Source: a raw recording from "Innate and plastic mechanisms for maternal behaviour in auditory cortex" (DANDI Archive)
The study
Isolated mouse pups emit ultrasonic distress calls, and virgin females can learn to retrieve them while co-housed with a mother and litter. The authors imaged calcium in excitatory or inhibitory neurons of the auditory cortex of female mice during pure tones, recorded pup calls, and calls made faster or slower, to ask how much call sensitivity is innate and how experience and oxytocin shape it.

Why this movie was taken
It is one of many recordings, at the baseline stage before co-housing; NV115 (C57BL/6) was also imaged later. Excitatory neurons are seen in vivo by two-photon microscopy; a cell brightens as calcium rises with firing (indicator not recorded). Tempo-morphed pup calls were played, but sound times are not stored. The session name contains '71b', listed among the prototype calls; its '1554ms' and '500ms' are unexplained. One grey panel, 59.14 s, 232 frames at about 3.9 per second, excerpted from raw frames 224-457 of 820. A three-frame running mean (0.8 s) and slight smoothing blur fast events; contrast is fixed (gamma 0.7), with no motion or bleaching correction. Scale is not recorded; the view may be rotated or mirrored. The excerpt was not chosen for its content and may be uneventful.

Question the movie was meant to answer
Do excitatory neurons in a pup-naive female's auditory cortex change in brightness while tempo-morphed calls are played, and if so which cells and when?

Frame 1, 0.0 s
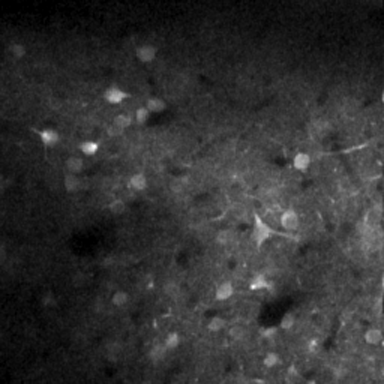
The auditory cortex here is a sheet of excitatory neurons that turn sound into sparse spikes. In such cells, thalamic and local glutamate input depolarizes the membrane. Each burst of spikes opens voltage-gated calcium channels, and the indicator brightens within a fraction of a second, then dims over one to several seconds, at a pace set by calcium removal and by the indicator itself. Local inhibition normally keeps most cells quiet and shapes which call rhythms drive them. Playing pup calls at altered tempos asks how far that tuning exists before a female has lived with pups.

A few dozen labelled somata sit in a haze of fine dendrites and axons, the neuropil, with unlabelled gaps that are probably blood vessels and cells lacking indicator. One central neuron shows a tapered body with thick processes, and its round neighbour has a brighter rim around a dimmer centre, as expected when indicator stays out of the nucleus. Other somata, including a bright trio on the opposite side of the field, look more filled, which could reflect recent firing, strong expression or indicator entering the nucleus.

This frame cannot separate active cells from heavily labelled ones, because resting brightness mixes calcium with expression and focal depth. It serves as the reference: firing would show as a transient rise in a particular cell.

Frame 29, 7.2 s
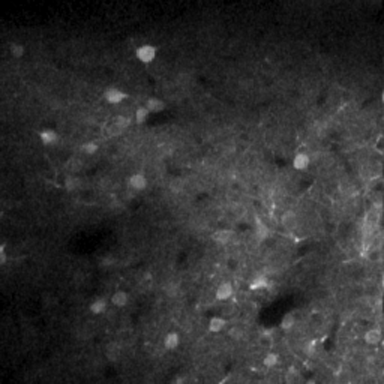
Excitatory neurons fire here one or a few at a time, as expected of a sparsely active cortex; in awake rat auditory cortex, sounds drive strong firing in fewer than 5% of neurons at any instant [PMC2214813]. The round neuron to the side of the tapered cell, with a long process running nearby, fires again before its first signal has cleared: it dips by 2.3 s, peaks near 3.8 s and loses half of that rise in about 1.5 s as calcium is removed. The pear-shaped member of the bright trio, on the opposite side of the field, rises over nearly the same second and peaks near 3.1 s, from shared input or coincidence.

The neuron nearest the dark edge stays dim through 4.9 s, then jumps by 5.9 s and is still bright at 7.2 s, as spiking calcium entry would produce. The inner member of the trio only dims, so much of its starting brightness was probably calcium left from earlier firing. The tapered neuron and its rimmed neighbour fade more gradually.

Fine processes light up in changing places and are widespread at 7.2 s. Quiet somata and vascular gaps hold their place and outline meanwhile, so calcium in dendrites or axons is the better reading. Without sound times, none of this can be assigned to calls.

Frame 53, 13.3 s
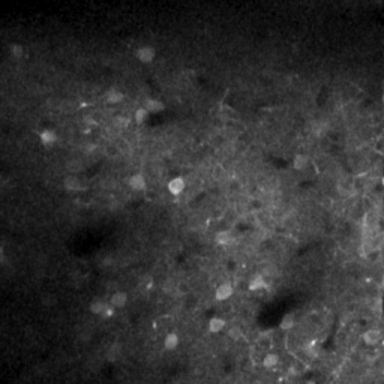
A previously silent excitatory neuron now fires. Near the centre, a cell with only a faint ring-like outline until 12.3 s is among the brightest by 13.3 s, about half of that climb falling near 13.1 s. Its rim is as bright as or brighter than its centre, as expected when calcium rises in cytoplasm while the nucleus holds little indicator. The ring seen at 10.2 s is probably its resting outline, since the cell's brightness is flat until about 12.5 s.

Meanwhile the neuron nearest the dark edge and the round neuron on the opposite side fade over several seconds, so calcium is still clearing or firing tapers off. The outermost member of the starting trio rises modestly from 12 s.

A thin, branched fibre between these cells brightens by 9.2 s, is strongest at 10.2 s and has largely faded by 12.3 s, while nearby somata stay steady. A group of neurites on the far side of the field had its own transient just before, peaking near 8.7 s. Local calcium entry in dendrites or axons explains both, though their parent cells are not identifiable. The activity stays staggered across cells, and its link to calls remains unknown.

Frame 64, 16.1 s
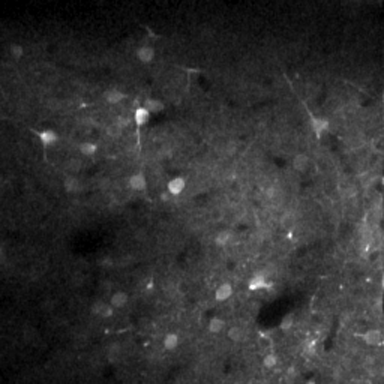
Several excitatory neurons fire within about two seconds of one another. The neuron beside the large, probably vascular, gap and the inner member of the starting trio both climb near 14.8 s, the central neuron takes a second step up to a peak at 15.1 s, and a neuron bordering the smaller dark gap jumps by 15.6 s and is brighter still at 16.1 s while the soma touching it barely changes. A straight process leaving this last cell brightens with it, as expected if spikes travel back into a dendrite and open calcium channels there.

Across the field, a pyramidal-looking neuron with a long, probably apical, dendrite emerges at 15.6 to 16.1 s, and a bright punctum lights up beside the faint tapered neuron, which itself stays near rest. Shared input, including sound, could recruit these cells together, but independently timed cells would also cluster this closely fairly often.

As the central neuron brightens, its dim centre fills in and a small body beside it rises and begins to fade in step with it. That timing fits calcium reaching most of the cell and a co-active neighbour or dendrite. Quiet somata and vascular gaps do not shift, so refocusing is a poor explanation.

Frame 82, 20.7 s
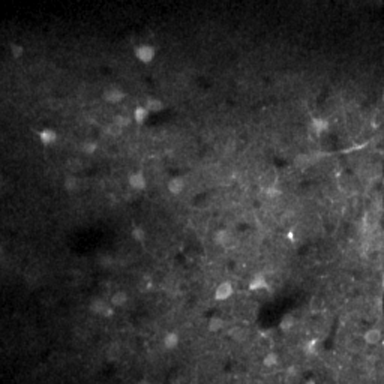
The cells that rose together are now recovering, while others take over. The neuron bordering the smaller dark gap and the central neuron decline gradually over about 4 s, the first along with its process, as calcium clearance outpaces entry once spiking slows. The process is dark again by about 18 s, before its soma, as expected because dendritic signals decay faster than somatic ones [PMC6974354]. The pyramidal-looking neuron peaks later, around 17.4 s, then its soma and long dendrite fade.

The neuron nearest the dark edge rises again by 16.9 s and peaks near 17.9 s, some 11 s after its first event, so one cell can be re-engaged. It then falls, but about half of its rise remains at 20.5 s, so a few further spikes or slow clearance probably prolong the signal.

Beside the pyramidal-looking neuron, a thick dendrite goes through two transients, near 17.2 s and again at 20.7 s. It runs up to the dim round neuron, whose soma does not brighten, so it may belong to another cell or carry a local dendritic signal. A punctum by the tapered neuron and a small cell beside the other dark gap also rise near 20 s. Call timing remains unknown.

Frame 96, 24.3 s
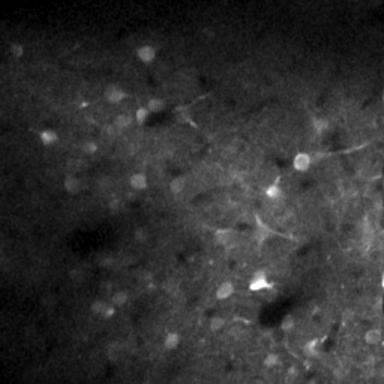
Excitatory neurons fire in two clusters here. A barely visible neuron rises by 21.2 s and peaks near 22.3 s together with the thick process leaving it, as expected if spikes spread calcium entry into a dendrite. Fine branches beside the smaller dark gap rise at the same time around a very faint soma, so these two cells may share input.

The neuron beside the large gap then jumps near 23.6 s and is at its peak by 24.1 s, while the round soma next to it does not follow, so proximity alone does not recruit a cell. The tapered neuron rises only weakly, by 24.3 s. Almost simultaneously the round neuron that was active at the start, quiet since about 12 s, fires again: it appears first as a ring at 23.8 s and fills in by 24.3 s, as calcium rises in cytoplasm and then reaches the nucleus or saturates the view through the cell. The dendrite ending beside it dims over the same second, which supports a different owner.

By 24.3 s the cell with the thick process has stopped fading and the branches at the smaller gap strengthen again. The neuron nearest the dark edge ends its slow decline. Whether a call drove the near-coincident rises remains unknown.

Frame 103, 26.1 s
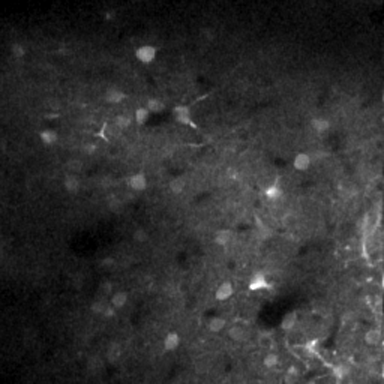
Several excitatory neurons fire again while others wind down, and fine processes take over in new places. The neuron with the thick process climbs to a second peak near 25.1 s, and the cell at the smaller dark gap emerges with its branches, half-way up by 24.8 s and brightest at 25.9 s. Its soma and branches strengthen together, so the branches probably belong to it. This is the second time within four seconds that these two cells rise together. The neuron nearest the dark edge also fires a third event, peaking near 25.6 s.

The round neuron peaks at 24.6 s and then dims, its centre now slightly brighter than its rim, as calcium clears from the cytoplasm while some signal stays in or over the nucleus. The dendrite beside it is nearly gone by 25.9 s. The neuron beside the large gap fades only slightly, so its calcium has yet to clear or firing continues, while the tapered neuron returns to near rest.

A three-pronged process appears from 24.8 s, and neurites and puncta at the far side strengthen from 25.6 s. Somata and vascular gaps keep their places and outlines, so local dendritic or axonal calcium explains this better than tissue tilting.

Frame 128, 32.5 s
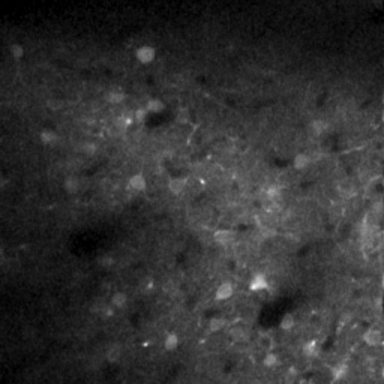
A set of processes on the far side of the field goes through a shared calcium transient. A long neurite, a bright punctum, a beaded neurite and the branched cell with its thick process all strengthen by 27.1 s, are near their peak around 27.4 s and fade between 29.2 and 31.5 s. Round somata among them hold fairly steady. This joint rise and gradual decay is calcium entry and clearance, perhaps in dendrites or axons of one or more co-active neurons.

The neuron beside the large gap stays bright throughout, declining slowly with small renewed rises, so it probably keeps firing at a low rate or clears calcium slowly. The central neuron with an upward process loses its signal gradually, as do the neuron nearest the dark edge and the cell with branches at the smaller gap, which is faint by 32.5 s.

Between 31.5 and 32.5 s, small bright spots and a neurite crossing a pale round soma light up at scattered sites. Nothing else in the tissue is displaced, so these are probably a new group of active dendrites or axons. Call timing remains unknown.

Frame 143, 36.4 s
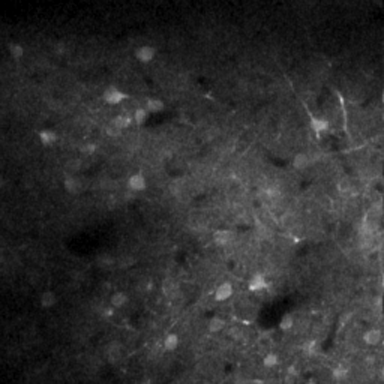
Excitatory neurons fire in two staggered waves. Two members of the starting trio, the pear-shaped cell near the smaller dark gap and the outermost one toward the field's edge, jump together near 34.3 s, peak at about 34.8 and 35.1 s, then start to dim, as expected when a spike burst gives way to calcium clearance. Their shared onset could reflect common input, including sound, or chance.

On the opposite side, the pyramidal-looking neuron, dim until about 35.3 s, brightens at 35.8 s and is stronger at 36.4 s, its second event and some 19 s after the first. Its long, probably apical, dendrite rises with it, consistent with spikes invading the dendrite, while the nearby round soma does not follow. A separate neurite alongside rises too, probably from a co-active cell.

Between these waves, a punctum with fine processes brightens from 33.8 s, peaks near 35.1 s and is still fading at 36.4 s, perhaps local dendritic or axonal calcium. The spots and neurite that lit up around 33 s lose their signal over a few seconds, a clearance-like decay. The neuron beside the large gap declines slowly but remains bright. Call timing is still unknown.

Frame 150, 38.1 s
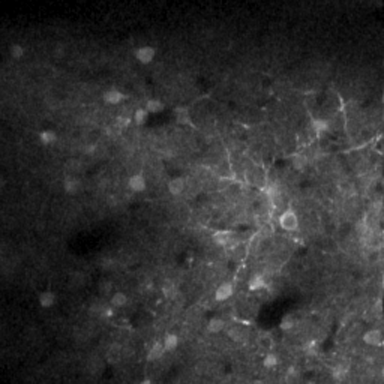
A branched dendritic arbor and then a separate-looking soma become active in turn. The arbor begins to rise near 37 s and strengthens steadily to 38.1 s, its branches converging on a hazy patch at the site of the neuron with the thick process, which brightens over the same second. That cell, or one just above or below it, is probably the parent. Spikes spreading into dendrites, or dendritic calcium spikes, could light many branches together; in visual cortex, sibling apical branches of one neuron share nearly all their calcium events [PMC6974354].

The ring-like soma beside it, the tapered neuron's rimmed neighbour from the start, is still at rest at 37.6 s, faint at 37.9 s and bright at 38.1 s. Its later, steeper rise suggests a second neuron, perhaps sharing input with the first, and its dim centre fits cytoplasmic calcium around a nucleus. The cell at the smaller dark gap also starts to rise near 37.4 s.

The pyramidal-looking neuron passes its peak near 36.6 s and its long dendrite fades, while beaded processes light up on its other side. The tissue does not move at this time, so these are calcium changes rather than refocusing. Any link to calls remains untestable.

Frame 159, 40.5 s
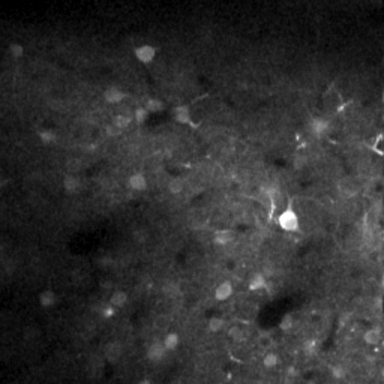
One excitatory neuron now fires the strongest burst in this part of the movie. The ring-like soma climbs steeply from 38.1 to 38.9 s, is brightest around 39.2 to 39.9 s and is only slightly dimmer at 40.5 s, so calcium entry probably outlasted a single spike. Its centre fills in, perhaps from calcium reaching the nucleus or bright cytoplasm blurring over it, though the soma also nears the display limit. A forked dendrite lights up from its apex by 38.4 to 38.9 s, consistent with spikes invading it.

One fork branch runs toward the hazy patch where the arbor converges, so the two may be less separate than their onsets suggest. The arbor peaks near 38.5 s and has lost about half its rise by 40 s while the soma stays bright, as expected because dendritic signals decay faster than somatic ones [PMC6974354]. Puncta and an angular process near the far edge rise over the same seconds, the latter strongest near 40.2 s, and a short process beside the ring-like soma outlasts the rest of the arbor. These opposite changes occur in still tissue, so they probably mark different active processes.

The cell across the smaller dark gap brightens with its processes by 38.9 s and peaks near 39.4 s, then eases. Shared input is possible, but call timing is unknown.

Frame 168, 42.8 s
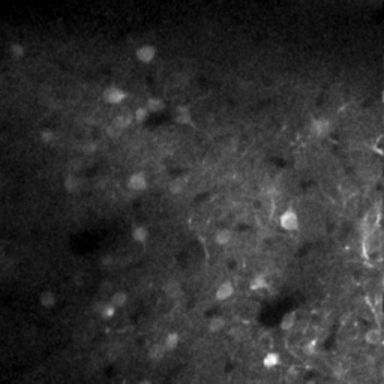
Excitatory firing passes to new cells as the strongest burst subsides. The ring-like soma dims steadily through 42.8 s but remains bright, consistent with calcium clearance outpacing entry once spiking slows. A round soma beyond the dark, probably vascular, gap from it begins to rise by 41.5 s, is intense at 42.0 to 42.5 s and only slightly dimmer at 42.8 s, so it probably fired a burst. On the opposite side, the pear-shaped soma brightens by 42.0 s and stays raised. Their similar timing could reflect common input or coincidence.

The small cell beside the other large dark gap emerges again from 41.0 s, its second event after the one near 20 s; its thin processes are clearest by 42.0 s and then weaken while its soma persists, as faster clearance in fine processes could explain. Near the field's edge, a dendritic or axonal bundle strengthens from 42.0 to 42.8 s as puncta and the angular process fade. One pale soma changes from streaked to round, probably because the active fibre that crosses it is losing its calcium signal; nearby quiet cells do not change. Call timing remains unknown.

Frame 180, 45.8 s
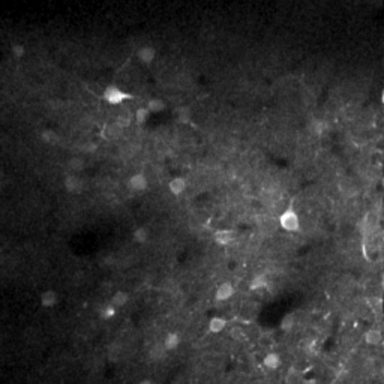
The pear-shaped neuron, only modestly raised before, fires the dominant burst. Its soma jumps by 43.3 s, is strongest around 44.0 to 44.8 s and stays bright to 45.8 s. Thin dendrites radiating from it are clearest near 44.5 s and then fade while the soma persists, consistent with spikes invading the dendrites and calcium clearing faster from thin branches. The three-pronged process nearby peaks slightly later, near 44.8 s; it also lit up near 25 s when the pear-shaped cell was quiet, so it probably belongs to another neuron. The round neuron beyond the vascular gap, the neuron nearest the dark edge and the one beside the other large gap all dim, as clearance would produce.

From 45.3 to 45.8 s, the central neuron and another soma near the vascular gap brighten at their rims, and the ring-like neuron stops dimming and rises again. A fibre crossing the pale round soma also relights, streaking it once more. These onsets fall within about half a second in tissue that is not moving, so real and near-coincident firing is the better reading, from shared input or chance. Call timing remains unknown.

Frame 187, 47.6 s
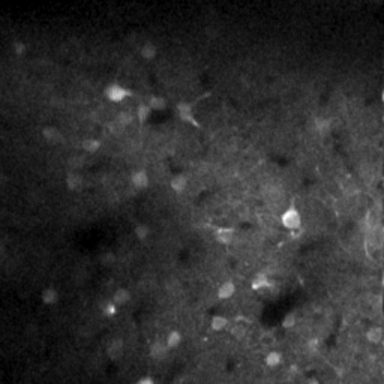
A neuron across a small, probably vascular, gap from the pear-shaped cell becomes active as that cell recovers. Its soma and two opposed processes strengthen together from 46.1 to 46.6 s, peak near 46.9 s and stay visible, as expected if spikes carry calcium entry into its dendrites. The ring-like neuron meanwhile completes a second burst, peaking at 46.6 s, about 7 s after its first, and then dims. The pear-shaped soma fades steadily and its fine dendrites are lost, consistent with clearance after its burst.

The tissue itself also moves slightly between 46.6 and 47.6 s: cells across the field are displaced by a small fraction of a soma, and quiet structures everywhere change a little. The events above began before that, which favours real activity, but the branched process that appears beneath the ring-like neuron, and the faint soma near the pear-shaped cell, could partly reflect the altered plane.

The two cells that had brightened at their rims reach their maximum near 46.1 s and already dim before the movement, so a brief burst and clearance fit them well. Beside the large gap, a cell brightens by 47.4 to 47.6 s, perhaps from firing. Call timing remains unknown.

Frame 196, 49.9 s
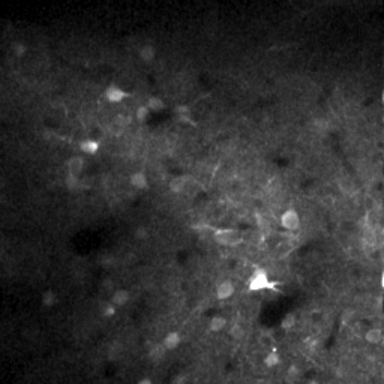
The neuron beside the large, probably vascular, gap turns its modest rise into a sustained, intense burst. Its soma jumps by 48.1 s, brightens further to about 49.2 s and is still intense at 49.9 s, so repeated spiking probably keeps calcium entry ahead of clearance, though display saturation hides the true peak. Short processes fanning toward the gap light up with it from 48.1 to 48.6 s, consistent with spikes invading its dendrites, while the round soma nearby barely changes.

Across the field, the inner member of the starting trio, near the pear-shaped cell, also jumps by 48.1 s and stays bright. These two cells rose together once before, near 14.8 s; repeated common input, including sound, is possible, but two matches could still be coincidence, and call timing is unknown.

The ring-like neuron dims steadily, its dim centre reappearing as the bright cytoplasm fades, and the two-process neuron eases, as clearance would produce. From 49.2 s, and especially at 49.7 to 49.9 s, fine neurites emerge around mid-field, probably the start of dendritic or axonal activity. The tissue is again displaced very slightly at this time, so a small change of plane may contribute.

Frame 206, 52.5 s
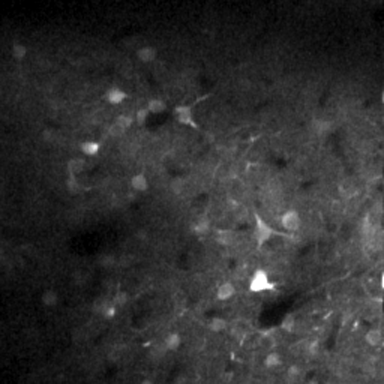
The tapered neuron next to the ring-like cell, largely quiet since it faded early on, fires a burst and then recovers. Only faint specks mark its position at 49.9 s, but by 50.4 to 50.7 s its soma and three thick processes are bright together, consistent with spikes invading its dendrites. It then loses half of the rise in about 1.8 s without changing shape, as calcium is cleared, while the ring-like cell stays nearly steady. Its form is probably pyramidal. Neurites toward the field's centre also strengthen by 50.4 s and have lost much of their signal by 51.7 s, so they are probably co-active. The inner member of the trio adds a second rise, peaking near 51.2 s.

The neuron beside the large gap remains saturated, so its burst or slow clearance continues, but its finest processes weaken by 52.5 s, probably because thin branches clear calcium faster.

The two-process neuron across the small gap from the pear-shaped cell rises again from 52.0 to 52.5 s. Scattered neurites and puncta emerge at the same time in tissue that has stopped moving, so they are probably further active dendrites or axons. Call timing remains unknown.

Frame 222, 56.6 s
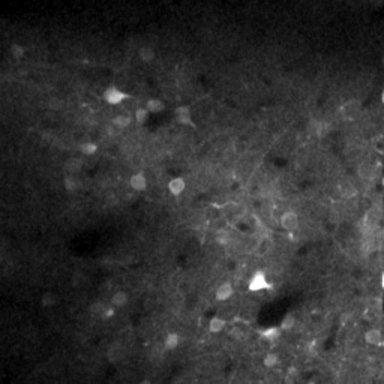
Excitatory firing moves across the large, probably vascular, gap and then to the opposite side of the field. A neuron on the gap's far edge from the saturated cell jumps by 53.3 s, peaks near 54 s with a side process and then dims slowly, as a burst followed by clearance would produce. A long neurite ending near the gap and several puncta strengthen at the same time but are nearly gone by about 55 s, perhaps axonal or dendritic calcium cleared faster than in a soma.

The pear-shaped neuron then fires again, about 11 s after its previous burst: its soma rises by 54.5 s and peaks near 55.3 s as fine dendrites reappear around it, then both ease. The two-process neuron and the tapered cell fade. The saturated neuron's brightest area has begun to shrink slowly, so clearance may now be overtaking entry.

Between 56.1 and 56.6 s, the central neuron that fired at 13 to 15 s brightens abruptly again, at first as a ring, while its round neighbour barely changes. Neurites emerge around the tapered cell simultaneously, with no displacement of the tissue, so they are probably active too. Call timing remains unknown.

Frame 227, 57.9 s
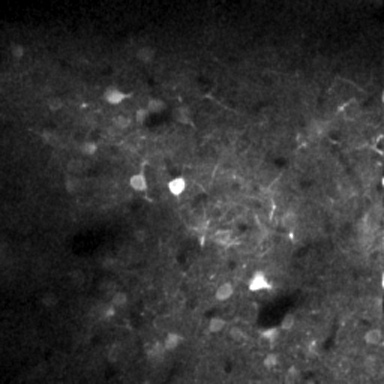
The mid-field neuron that had just begun to brighten now fires a sustained burst. Its soma climbs steadily from 56.6 s, its dim centre fills in, and by 57.9 s it is near display saturation, so calcium entry is still outpacing clearance. A faint thin process leads from it toward the strengthening neurite tangle, perhaps its own dendrite or axon, though continuity is uncertain.

Its round neighbour, almost steady until now, joins in about a second later: its rim and two opposed processes brighten by 57.1 to 57.3 s, then the soma eases slightly by 57.9 s after nearly doubling. Soma and processes rise and ease together, as a smaller burst spreading into its dendrites would produce.

The tissue is not displaced here, so the neurites emerging across the field, and a bright punctum beside the tapered cell that peaks near 57.3 s, are probably active dendrites or axons rather than newly focused ones. The cell beside the large gap remains close to saturation. Shared input to the neighbouring pair is possible, but call timing remains unknown.

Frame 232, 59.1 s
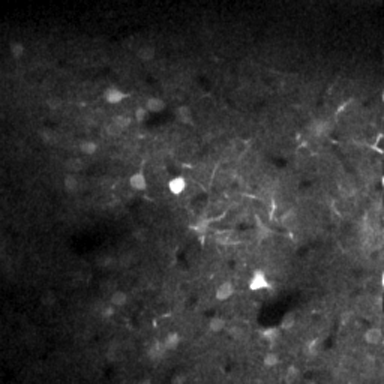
The mid-field neuron holds its burst to the end of the recording. Its soma reaches display saturation by 58.1 s and stays there, so repeated spiking or slow clearance keeps calcium high, though the true peak is hidden. Its round neighbour instead dims as both its processes fade, consistent with a smaller burst already clearing. The cell beside the large gap is still very bright, though its saturated core has been shrinking for several seconds.

Within and beyond the neurite tangle, two hazy bodies with radiating branches stand out, one with a wavy dendrite-like process that sharpens from 58.1 to 58.6 s. Both sites have been active before: the branches near the pyramidal-looking neuron and the angular process by the edge lit together near 40 s, and the starburst in the tangle near 50.5 s. The tissue stays in place, so calcium returning to the same dendrites or axons is more likely than a depth shift. The thin process that seemed to leave the saturated neuron is lost, leaving that link unproven.

Overall, excitatory neurons in this pup-naive female do fire, mostly in staggered bursts with occasional near-coincidences; without sound times, none can be called a call response.

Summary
Excitatory neurons of auditory cortex integrate synaptic input and spike sparsely; spikes admit calcium, and the cell dims as calcium is cleared, here typically by half in one to four seconds. Over 59 s these neurons fired mostly in staggered bursts, and many fired more than once. The round neuron peaked at 3.8 s and again at 24.6 s, the cell nearest the dark edge at 6.7, 17.9 and 25.6 s, and the pyramidal-looking neuron at 17.4 and 36.6 s. Several cells rose together at 14.6-16.4 s and at 23.6-24.8 s, and two members of the starting trio at 34.3 s. A branched arbor began to light near 37 s, before the ring-like soma beside it peaked at 39.4 s; that soma fired again at 46.6 s. The pear-shaped neuron peaked at 3.1, 34.8, 44.5 and 55.3 s, the tapered neuron at 50.7 s, and the mid-field neuron at 15.1 s and from 56.3 s to the end. The cell beside the large gap rose at 14.8 and 23.6 s and, most strongly, from 48.1 s to the end.

Thin processes usually faded before somata, consistent with faster dendritic decay [PMC6974354]. The tissue stayed nearly still except for a small movement at about 46.6-50 s, so most appearing and vanishing neurites are probably calcium transients rather than refocusing.

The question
The movie answers this partly. Individual excitatory neurons clearly change brightness during the session: the cell beside the large gap is modest at 0.0 s, bright at 24.3 s, dimmer at 38.1 s and saturated at 49.9 s; the mid-field neuron is faint at 0.0 s, bright at 15.1 s, mostly dim until 56 s and saturated at 59.1 s. The round soma beside the large-gap cell and several others hardly change, so this is not a uniform brightness change. Whether calls caused any of it is not answered at all. Sound times are missing, spontaneous firing would look the same, and the largest clusters of onsets are no tighter than shuffling the cells' timings often gives. Tempo preference and innate sensitivity cannot be judged from this excerpt.

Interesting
1. The arbor began to brighten nearly a second before the ring-like soma, and converged on the site of the neuron with the thick process, which rose with it. This could be dendritic spiking, or the arbor of that neuron or one just out of plane, driven by input shared with the ring-like cell. Confidence is high that calcium rose, low on ownership. Fast multi-plane imaging with a structural marker would test it.

2. The cell beside the large gap stayed at or near display saturation for about 10 s, its saturated core shrinking only slowly after about 51 s. Repeated firing, slow indicator kinetics or an overloaded cell could explain it; it cleared faster after its 24 s event, which argues against a permanently overloaded cell. Confidence in the long elevation is high, in its cause low. Targeted cell-attached recording, unsaturated raw data and later imaging of the same cell would separate these.

3. The cell with branches at the smaller gap and the neuron with the thick process rose within about 0.3 s of each other three times, near 21, 24.5 and 37.3 s. When cell timings were shuffled, any pair matched that often in only about 2% of trials, so they could share input. Confidence is low, because the third rise mixes with the arbor's haze and the first branch signal is weak. Correlations across long silent and sound trials, with sound times and a calcium-independent reference label, would test it.

